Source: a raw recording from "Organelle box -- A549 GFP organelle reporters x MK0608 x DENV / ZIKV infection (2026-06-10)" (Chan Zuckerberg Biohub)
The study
Live A549 human lung adenocarcinoma cells carry a GFP organelle marker and an mCherry virus reporter. They are filmed with or without dengue or Zika virus, and with MK-0608, an inhibitor of viral genome replication, or its solvent DMSO.

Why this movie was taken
It is one field of the uninfected, DMSO (vehicle) control, one of nine listed for this condition with this marker; fields of a well may overlap and are not independent replicates. It was not chosen for what it shows and may be uneventful. Top left: GFP-SEC61B (endoplasmic reticulum), a maximum projection that may not span the full cell depth. Top right: label-free phase, one plane. Bottom left: mCherry pAL40, a dengue infection sensor; from general knowledge, such sensors are anchored in the ER and move into the nucleus when cut by viral protease. Bottom right: merge, GFP green, mCherry magenta. Spinning-disk confocal, 0.352 µm per pixel, fixed contrast, gamma 0.7; bright parts can saturate. No correction for bleaching, drift or focus. Only four frames, at 0, 6, 12 and 18 h after the first, so cells can move, divide or detach unseen.

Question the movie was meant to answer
Without virus or drug, how do the ER marker, the sensor's distribution and the cells look over 18 h, and does anything change?

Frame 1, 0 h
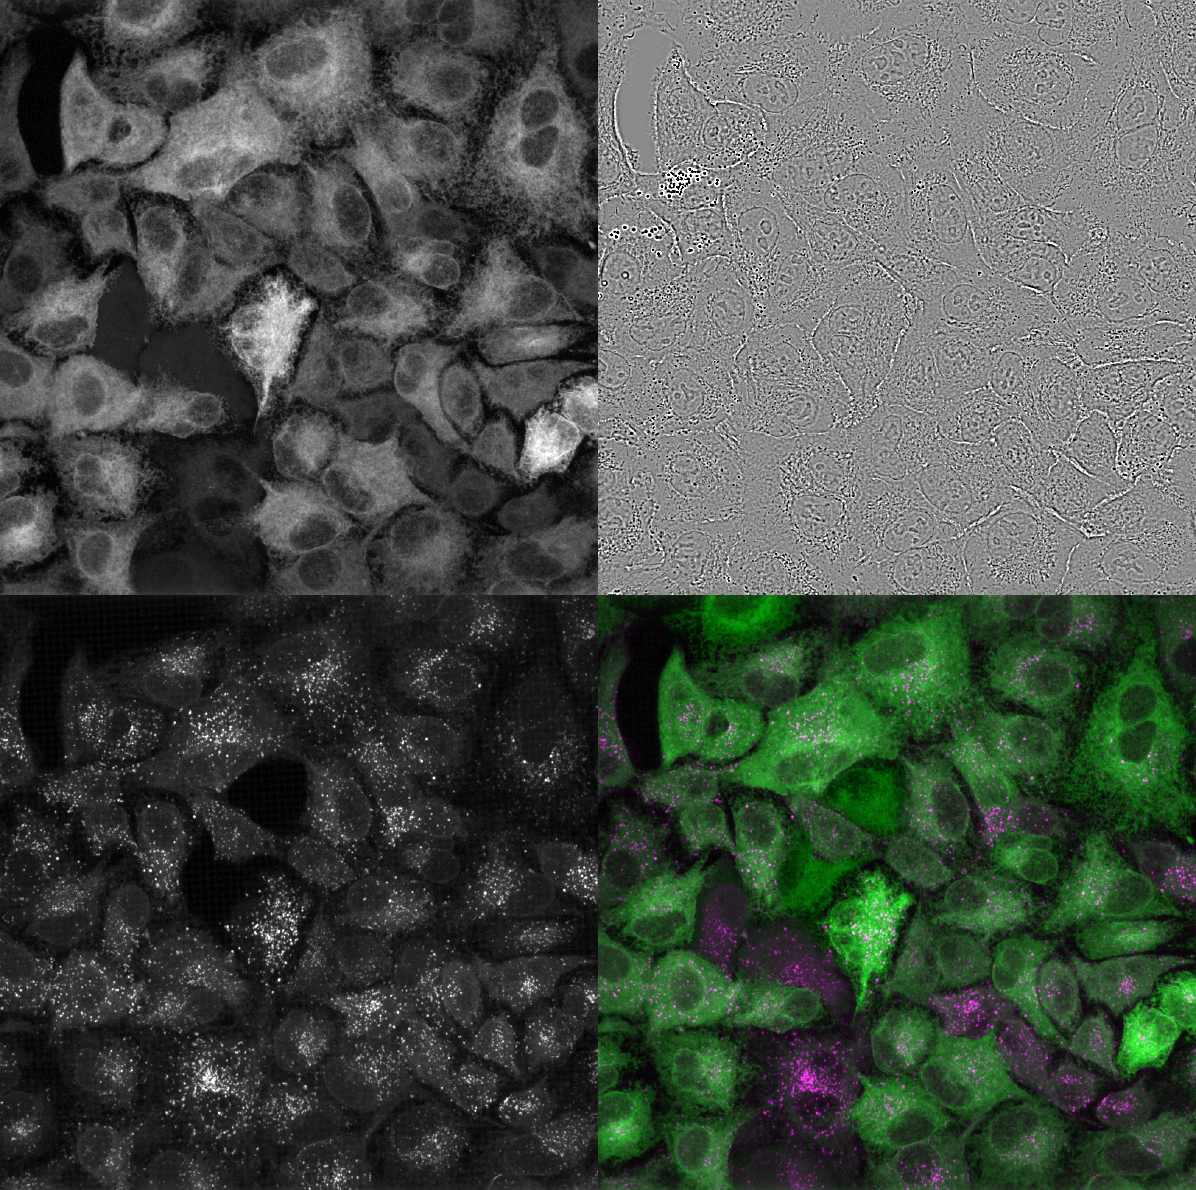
These A549 cells form a nearly continuous epithelial sheet, with one cell-free gap, and the proteins being followed report on their endoplasmic reticulum. SEC61B is a small tail-anchored subunit of the translocon, the channel that passes new proteins into the ER, so its GFP fusion marks the ER membrane, including the nuclear envelope. Dengue and Zika replicate on remodelled ER, and the pAL40 sensor should stay outside the nucleus until viral protease cuts it. With no virus and only DMSO, this field tests how much both markers and the cells change on their own.

At the start the ER looks ordinary: dense around the nucleus, thinning into a lacy network at the cell edges, with nuclear rims outlined. Flat interphase nuclei with nucleoli in phase suggest a healthy sheet. SEC61B level varies widely, from a few very bright cells to nearly unlabelled ones, and at least two GFP-positive cells lack the sensor, as expected of a mixed transduced population.

The sensor gives a faint cytoplasmic haze plus many puncta, often clustered beside the nucleus, and nuclei are not enriched, consistent with uncut sensor. The puncta are probably lysosomes holding acid- and protease-resistant mCherry, though aggregates are possible; no lysosome marker is present to decide.

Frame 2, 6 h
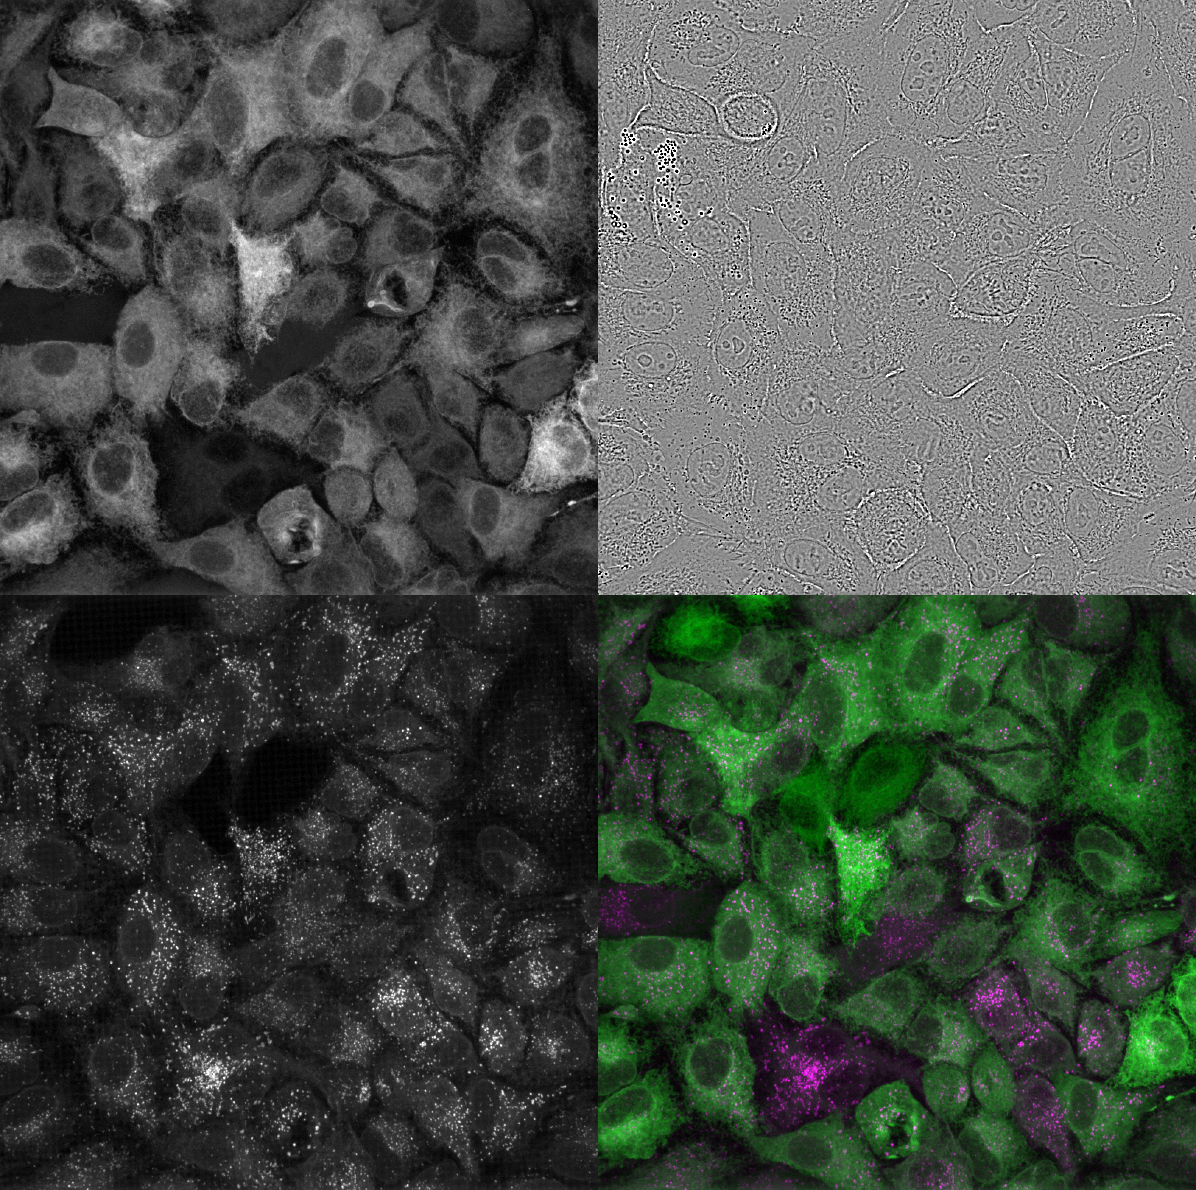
The sheet is still migrating and probably dividing. Cells have spread into the former gap, while the very bright SEC61B cell has moved about 22 µm, shortened its tail and reshaped against its neighbours. The large two-nucleus profile has barely moved, so this is cell rearrangement rather than stage drift.

Two cells are probably in mitosis. Each has an irregular dark zone edged by bright ER, from which the sensor is also excluded, and in phase the smooth nuclear outline and nucleoli are replaced by short dark bars that could be condensed chromosomes. In animal cells generally, the nuclear envelope merges into the ER at mitosis, and in many the ER becomes largely sheet-like (PMC3501164). A DNA marker would be needed to prove it. Two small oval cells side by side carry sensor puncta clustered on their facing sides, as recent daughters might, but their division was not seen. Beside the filled gap, another cell has rounded up with a bright phase rim and no clear nucleus; it may be entering mitosis or only poorly attached.

Elsewhere the ER remains lacy with clear nuclear rims. The sensor remains punctate without nuclear enrichment, so there is no sign of cleavage. Its absence persists in the neighbouring GFP-positive cells, supporting a stable expression difference.

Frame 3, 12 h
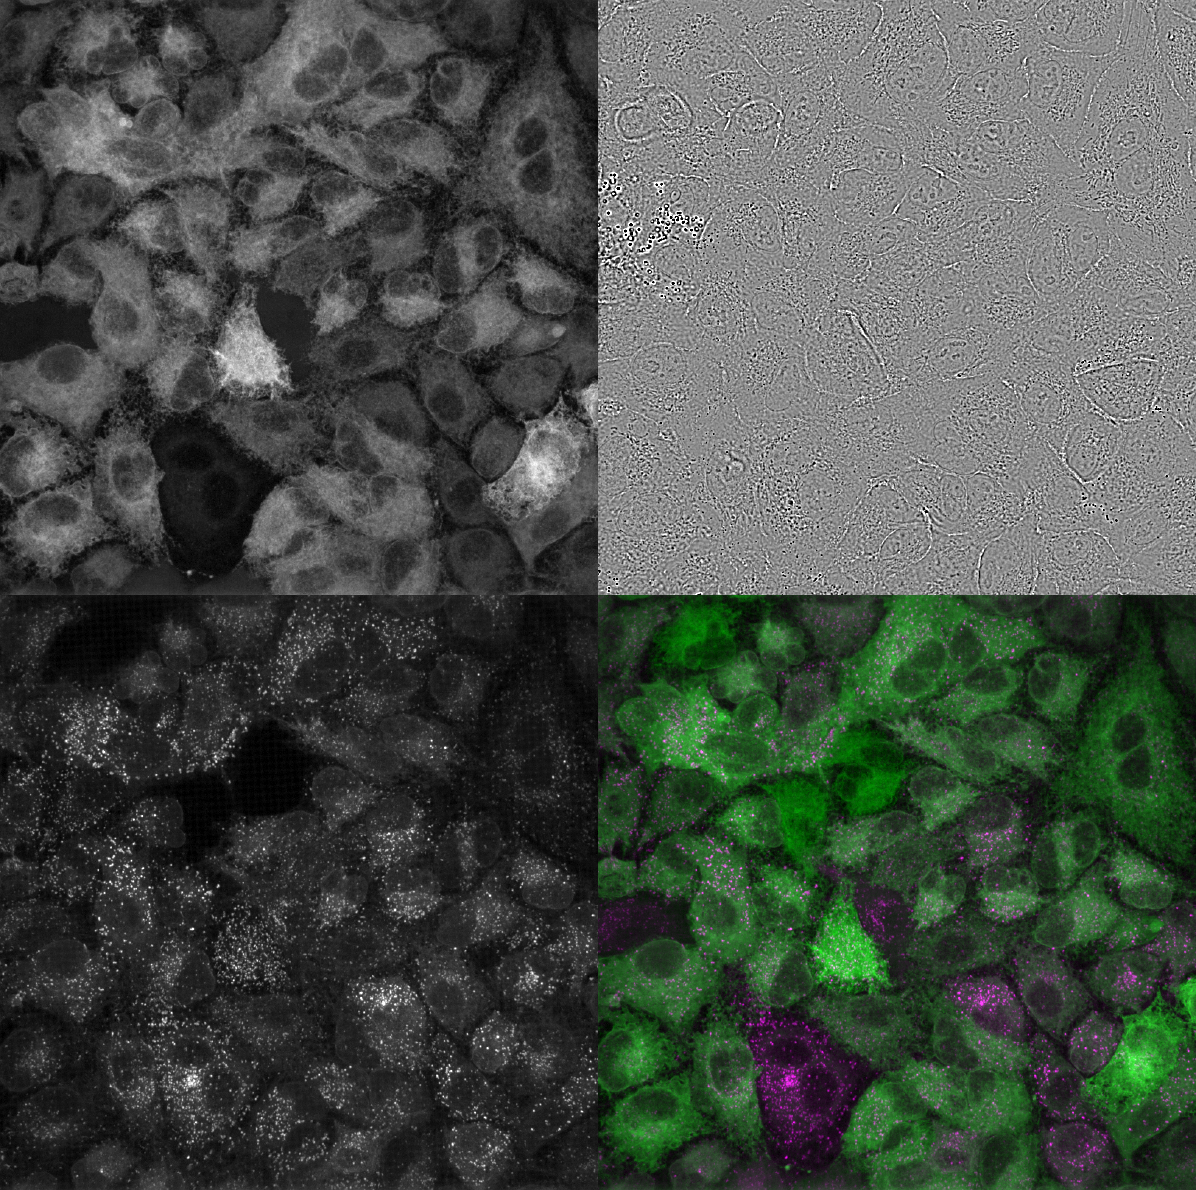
The two cells suspected of mitosis have probably divided and rebuilt an interphase ER. Neither dark-centred profile remains. Near the upper one sits a pair matched in SEC61B brightness, with ER massed on one side of outlined, lobed nuclei. Near the lower one lie two possible pairs, and the two small ovals were close by, so its daughters cannot be singled out. This favours mitosis over vacuolation or early death, although six hours between frames leaves division and lineage unproven. Near the former gap, where one sensor-carrying cell lay beside sensor-negative ones, two small sensor-carrying cells now sit together, probably another division. The rounded cell has given way to less refractile round profiles with nuclei visible.

The sheet keeps rearranging: the very bright SEC61B cell has moved about 30 µm, reversing its earlier course, and has become a triangle with a ragged, reticular ER edge. Two cells keep paired nuclei, the large one and a sensor-rich, SEC61B-poor one, so these are probably stable binucleate cells, not divisions in progress. The remaining areas dark for SEC61B beside the bright cell and at the sheet's flank carry sensor signal, so they are cells lacking the ER marker rather than gaps.

The sensor remains punctate, with nuclei unenriched even after these presumed divisions, giving no sign of cleavage.

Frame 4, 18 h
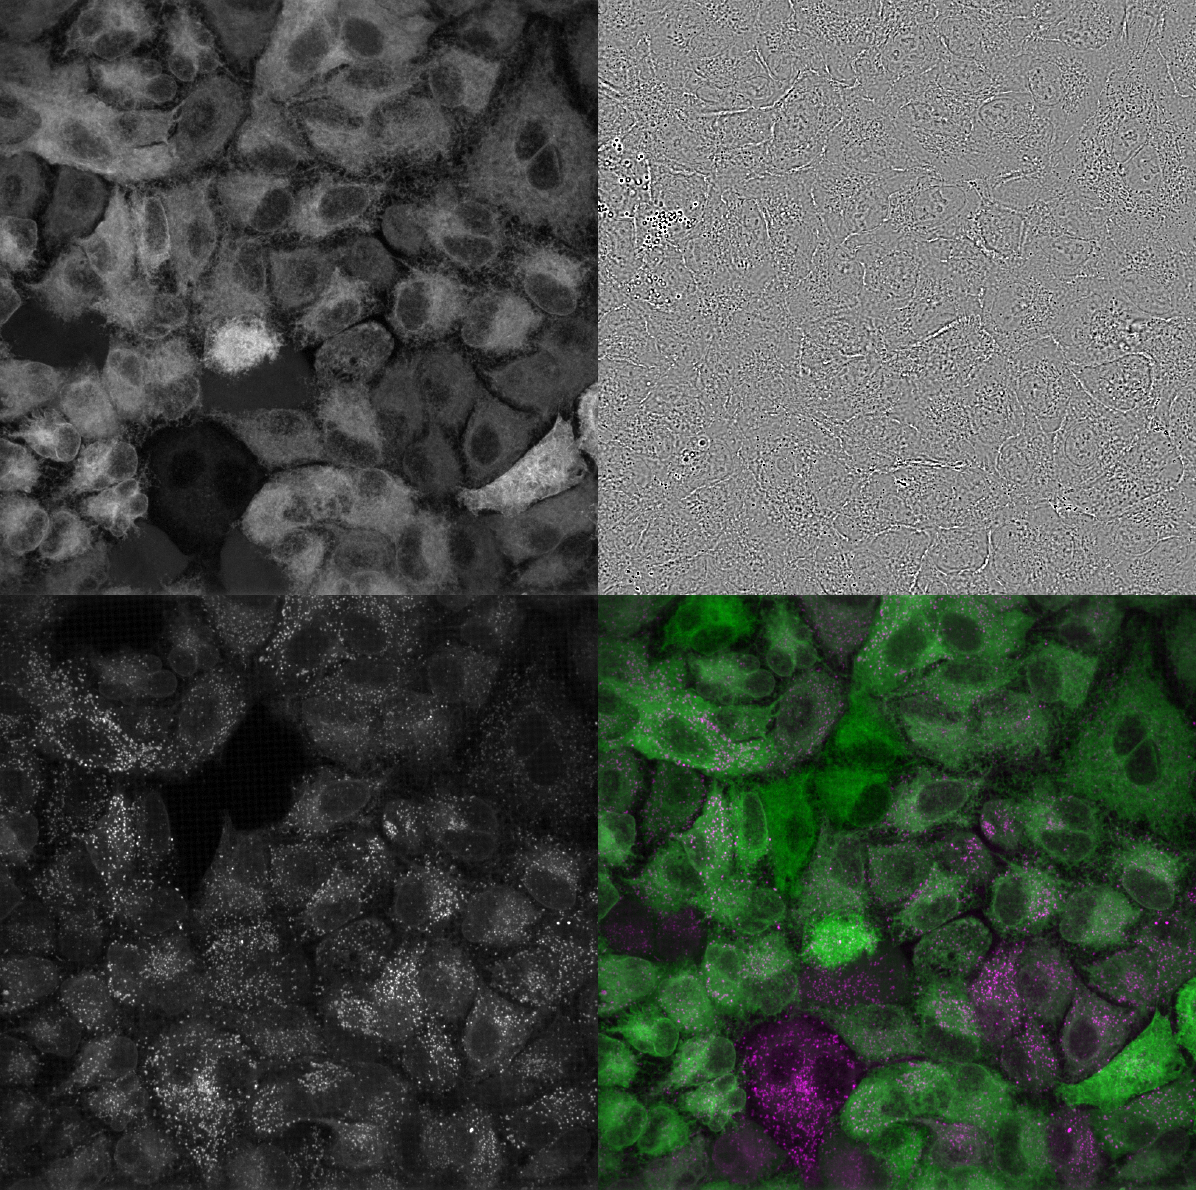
The sheet keeps proliferating and rearranging while its ER stays broadly normal. Where three larger cells lay beside the sensor-rich binucleate cell, about six smaller ones now cluster, with ER massed on one side of outlined nuclei, as in the earlier presumed daughter pairs. Several divisions in this interval are likely, though none was seen.

The very bright SEC61B cell has pulled in its ragged edges, its bright area falling by about a third without brightening, and its SEC61B-poor neighbour fills the space beside it. Phase shows no refractile rounded edge there, so retraction or crowding by neighbours is more likely than rounding before division. Nearby, a cell that had an ordinary nucleus with nucleoli now shows no clear nuclear rim, and its ER is pierced by small holes; early mitosis or vacuolation could explain this. The broad ER-rich profile beside the binucleate cell, with several ER-poor lobes, holds three separate clusters of sensor puncta where three cells lay before. It is therefore probably a group of closely packed cells, one perhaps with a lobed nucleus, rather than one giant cell. Both binucleate cells persist, supporting a stable state.

The sensor remains punctate without nuclear enrichment, and sensor-negative cells persist. Over 18 h, uninfected cells therefore show motility, probable division and variable ER shape, but no sign of sensor cleavage in the sampled frames.

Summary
These uninfected A549 cells form a motile, probably proliferating sheet. SEC61B, a subunit of the ER protein-import channel, marks the ER. The dengue sensor should stay outside nuclei unless viral protease cuts it. At 0 h the ER was dense around outlined nuclei and lacy at cell edges, and the sensor was a haze that also traced nuclear rims, with many puncta. By 6 h cells had filled the initial gap, one had rounded up, and two had cleared both markers from a central zone and lost their nuclear outline in phase, probably in mitosis. By 12 h ordinary-looking cell pairs stood near those positions, suggesting division and ER rebuilding, though the lower cell's daughters cannot be singled out. By 18 h smaller cells clustered beside the sensor-rich binucleate cell, so further divisions are likely. The brightest SEC61B cell moved about 22 µm one way and 30 µm back, and its bright area fell by roughly a third between 12 and 18 h, showing how far shape and movement remodel the ER without infection. No division was caught in progress from start to finish.

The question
The movie answers largely, for one field. In all four frames most cells keep perinuclear ER, outlined nuclei and a lacy periphery, and the sensor stays punctate without nuclear enrichment: in sampled nuclei it is 0.7 to 0.9 times the surrounding level at every time, including after presumed divisions. The sensor can respond: in two dengue-infected DMSO fields of the same dataset, more than 40 nuclei each fill with sensor by 18 h, about 15 times brighter than their surroundings, and the ER packs into bright masses beside the nucleus. Neither occurs here. A similar published reporter also shows no nuclear rise in uninfected cells (PMC9640912). What changes is cell position, shape and probably number, plus ER clearing in presumed mitosis. One-sided ER and lobed nuclei are present from 0 h and also in another uninfected field, so they should not be taken for a viral effect. The brightest sensor signal falls by about a fifth over 18 h in both uninfected fields, which bleaching, focus or dilution by growth could explain. Fields of one well are not independent replicates, and six-hour gaps hide brief events.

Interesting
1. Two binucleate cells persist from 0 to 18 h, and nuclei divided into lobes are common from the start. Some earlier divisions may have failed or rebuilt uneven nuclei. Persistence is fairly sure; the cause is a guess. Test: a DNA marker, imaged every 5 to 10 minutes.

2. Sensor puncta cluster tightly beside the nuclei of the sensor-rich cell at 0 and 6 h, then loosen from 12 h: the share of punctate signal within 5 µm of the densest point falls from about 19% to 12%, though it stays densest between the nuclei. Sensor-negative cells show only background signal, which argues against autofluorescence. Lysosomes holding mCherry could be repositioning; loosening is moderately sure, identity is not. Test: LAMP1 or LysoTracker, with a microtubule inhibitor.

3. Refractile granules persist in one area in phase from 0 to 18 h, inside cells with intact nuclei. They could be lipid droplets or lamellar bodies (A549 cells resemble alveolar type II cells); remains of a dead cell taken up by neighbours are less likely. Confidence is low. Test: neutral-lipid and lamellar-body dyes with a death marker.

